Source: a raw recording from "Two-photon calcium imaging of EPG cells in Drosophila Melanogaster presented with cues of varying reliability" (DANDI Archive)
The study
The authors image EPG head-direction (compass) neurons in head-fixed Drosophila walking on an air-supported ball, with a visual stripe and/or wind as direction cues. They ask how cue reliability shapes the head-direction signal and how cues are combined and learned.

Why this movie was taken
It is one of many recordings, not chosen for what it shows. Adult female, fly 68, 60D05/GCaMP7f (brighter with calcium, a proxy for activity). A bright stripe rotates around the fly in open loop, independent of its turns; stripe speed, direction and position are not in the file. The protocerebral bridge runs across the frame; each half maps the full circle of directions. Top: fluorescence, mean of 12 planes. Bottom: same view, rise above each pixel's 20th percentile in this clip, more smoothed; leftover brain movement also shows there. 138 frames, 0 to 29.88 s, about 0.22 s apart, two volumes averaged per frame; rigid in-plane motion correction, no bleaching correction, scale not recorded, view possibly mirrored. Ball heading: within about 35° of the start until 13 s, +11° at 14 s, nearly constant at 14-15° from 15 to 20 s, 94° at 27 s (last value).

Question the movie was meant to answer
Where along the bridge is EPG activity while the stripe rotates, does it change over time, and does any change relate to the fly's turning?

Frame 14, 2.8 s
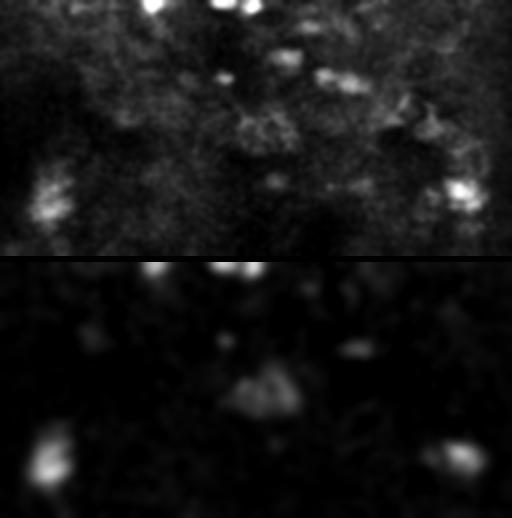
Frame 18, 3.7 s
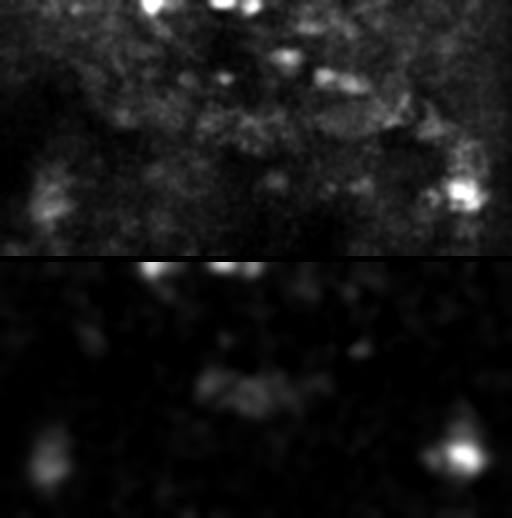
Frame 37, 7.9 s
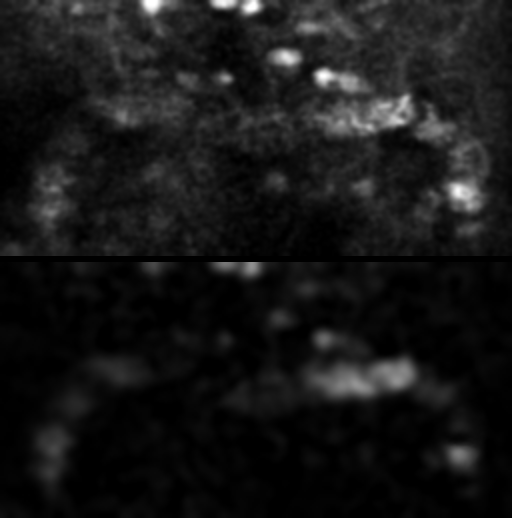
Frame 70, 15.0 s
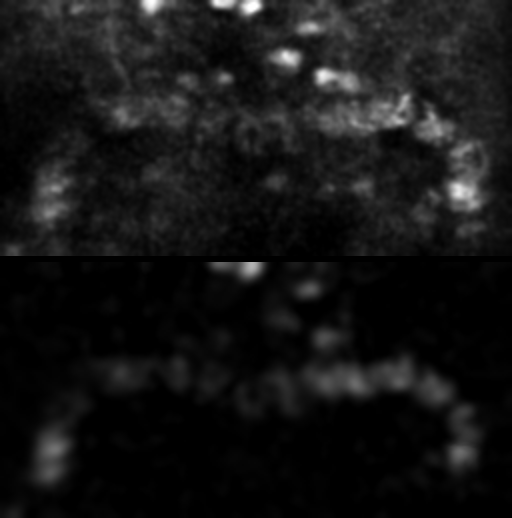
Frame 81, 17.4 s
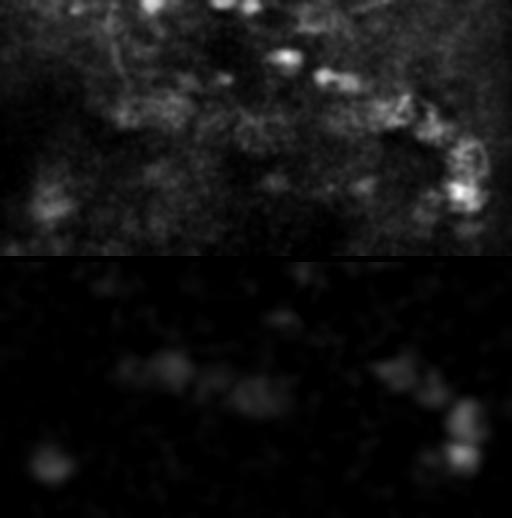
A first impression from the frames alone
The bump seems to run backwards for about a second before the large jump, so one 'lap' may be a phase slip. Seen: at 11.8 s the clearest focus is the lateral end of the brighter half, with weak medial signal. At 12.6 s the peak is about the second glomerulus from that end. By 13.5 s the brightest patch on that half has moved one to two glomeruli closer to the midline, and the other half's patch has lost its medial tail. The kymograph line, placed medial to the 12.6 s peak, is grey at about 12.0-12.6 s and saturates only at about 12.9-13.3 s. Both halves therefore shift against the usual direction of travel. Activity then appears at the join by 13.7 s (Note 6). Inference: when a rotating cue gets more than half a turn ahead, a ring attractor may follow it by the shorter, backward route. The fly's fastest early turn (36° at 13-14 s) could also push the bump back. If so, each mid-arch pulse is not always a full forward lap, and the notes may overcount rotations.

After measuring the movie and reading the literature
Compass bump stalls, briefly backs up, then jumps
In one recording of a fly watching a circling bright stripe, the internal compass signal once stalled, slipped back slightly for about a fifth of a second and then reappeared elsewhere, while over the whole clip it kept to about one lap every four seconds.

The tests that would settle this finding cannot be run: stripe position, fast ball yaw and single volumes are not in the files. What follows separates what is seen from what is inferred.

Seen. The fly's compass neurons hold one bump of activity, copied in both bridge halves, and the copies agree (0.976). Over the clip the bump locks to a rotation of 91-94° per second. The paper lists 90° per second, so I infer one stripe lap about every 4 s.

The first reader saw about a second of backward travel before the move near 13.5 s. That is mostly not there. At 11.8-12.0 s activity switches to mid-circle, moves forward until 12.65 s and stalls until 13.1 s. Only in one frame step, 13.1 to 13.3 s, does it retreat, by 17° in one half and 11° in the other. Bins behind the peak nearly double on the right half while the peak fades, which decay alone would not give; estimated noise is smaller than the step, though the step was chosen after the fact. Static structures hold still.

The next frame is split: old activity lingers, a new focus appears, and the bin between them on the backward side stays dim. One half unwraps backward, the other forward. Each frame averages two volumes and 12 planes, and calcium decays slowly, so the split could come from averaging across a forward switch. The retreat could be a broadened bump rather than travel. A backward phase slip is therefore not shown.

The event is ordinary in size: tied smallest of 10 backward runs, beside six jumps over 90°. Only 3 of 6 jumps directly follow a lag above 40°; two start near lock and overshoot. A backward run ends just before 2 of 6.

Untested: cause. Turning is not required, since 3 of 6 jumps occur with constant heading. It may help: positive heading moved the bump the needed way early in another fly's closed-loop clip, but the bump moved the other way there at 18-19.5 s, a turn in the same fly's second clip had no such effect, and the best model needed no turning term.

Elsewhere, usable backward runs occur in 2 of 3 scored open-loop clips: many in a second clip of this fly, and one of 155° in another fly during a large turn. Stripe direction there is unknown.

Nearest known work opened is PMC5306390, which lists bumps sliding or jumping when a stimulus moves. What is left is one small instance under a steady cue. I could not see Extended Data Fig. 7. Verdict: a real, brief retreat, most likely imperfect tracking; stripe laps are probably not overcounted, bump laps are uncertain by about one.

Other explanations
Rivals overlap and do not sum to 1.
Phase slip by the backward route (first reader): 0.2. For: both halves step back once; right half unwraps backward. Against: R3 skipped, R8 and R1 lit in frame 63, left half and sum unwrap forward. The two routes end at the same place, one lap apart.
Two-volume averaging plus calcium decay across an abrupt switch: 0.6 for the split frame 63 alone. Against as a full account: R4-5 rise in frame 62 before the new focus appears.
Broadening or weakening of the bump as a new focus takes over, not travel: 0.4. For: frame 62 is broad (R4-R8 0.64-0.86), vector falls from 0.61 to 0.44. Not excluded.
Ordinary jitter picked after the fact: 0.3. For: tied smallest of 10 backward runs. Against: one-frame rise of 0.3-0.4 in R4-5 is far above quiet noise.
Motion or focus artefact: below 0.05.
Pulses overcounting stripe laps: 0.1; laps travelled by the bump are uncertain (6.1 in each half, 7.1 combined).

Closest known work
Nearest: PMC5306390 (opened, passages): bridge ring-attractor model that lists as known behaviour 'sliding or jumping between positions when an external stimulus moves', after Seelig and Jayaraman 2015. Same: slide-or-jump choice. Differs: a model with new, moving or competing cues. Left as new: only one imaged instance of a small retreat before a jump under a steadily rotating cue, cause unknown.
PMC12321575 (opened, source): same data and cue speeds; bump follows or ignores abrupt shifts; no open-loop retreat in passages read.
PMC5440168 (opened, one passage): cue jumps can reset the E-PG bump; mostly darkness data.
PMC11365315 (opened, one passage): ring-attractor cue-integration model; searched words gave no slip or cue-jump passage.
PMC10060160 (search abstract only, not opened): head-direction drift and reorientation.
Seelig and Jayaraman 2015 and Kim et al. 2017 were not found by search and not read, so prior reports there are not excluded.

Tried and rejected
Continuous 1 s backward run: rejected. Motion, focus, repeated frames, saturation: no support. Turning as a necessary cause of the jumps: against, 3 of 6 jumps at constant heading. Lag before every jump: against, 3 of 6 only. Driven-phase model: supports locking at +90°/s in the main clip, does not decide single events, inconclusive for 15982110. My earlier wording that other flies' backward steps were mostly low-vector was wrong: all 3 in 15982047 had a usable vector. Not run: shuffle test of retreat before jump; single volumes and planes; stripe position; fast yaw. Suggested times: at 0.9-1.1 s a -47° step; at 4.1-4.4 s a lag then a jump; at 26.2-26.4 s a small backward step near a -79° lag, then fast forward travel.

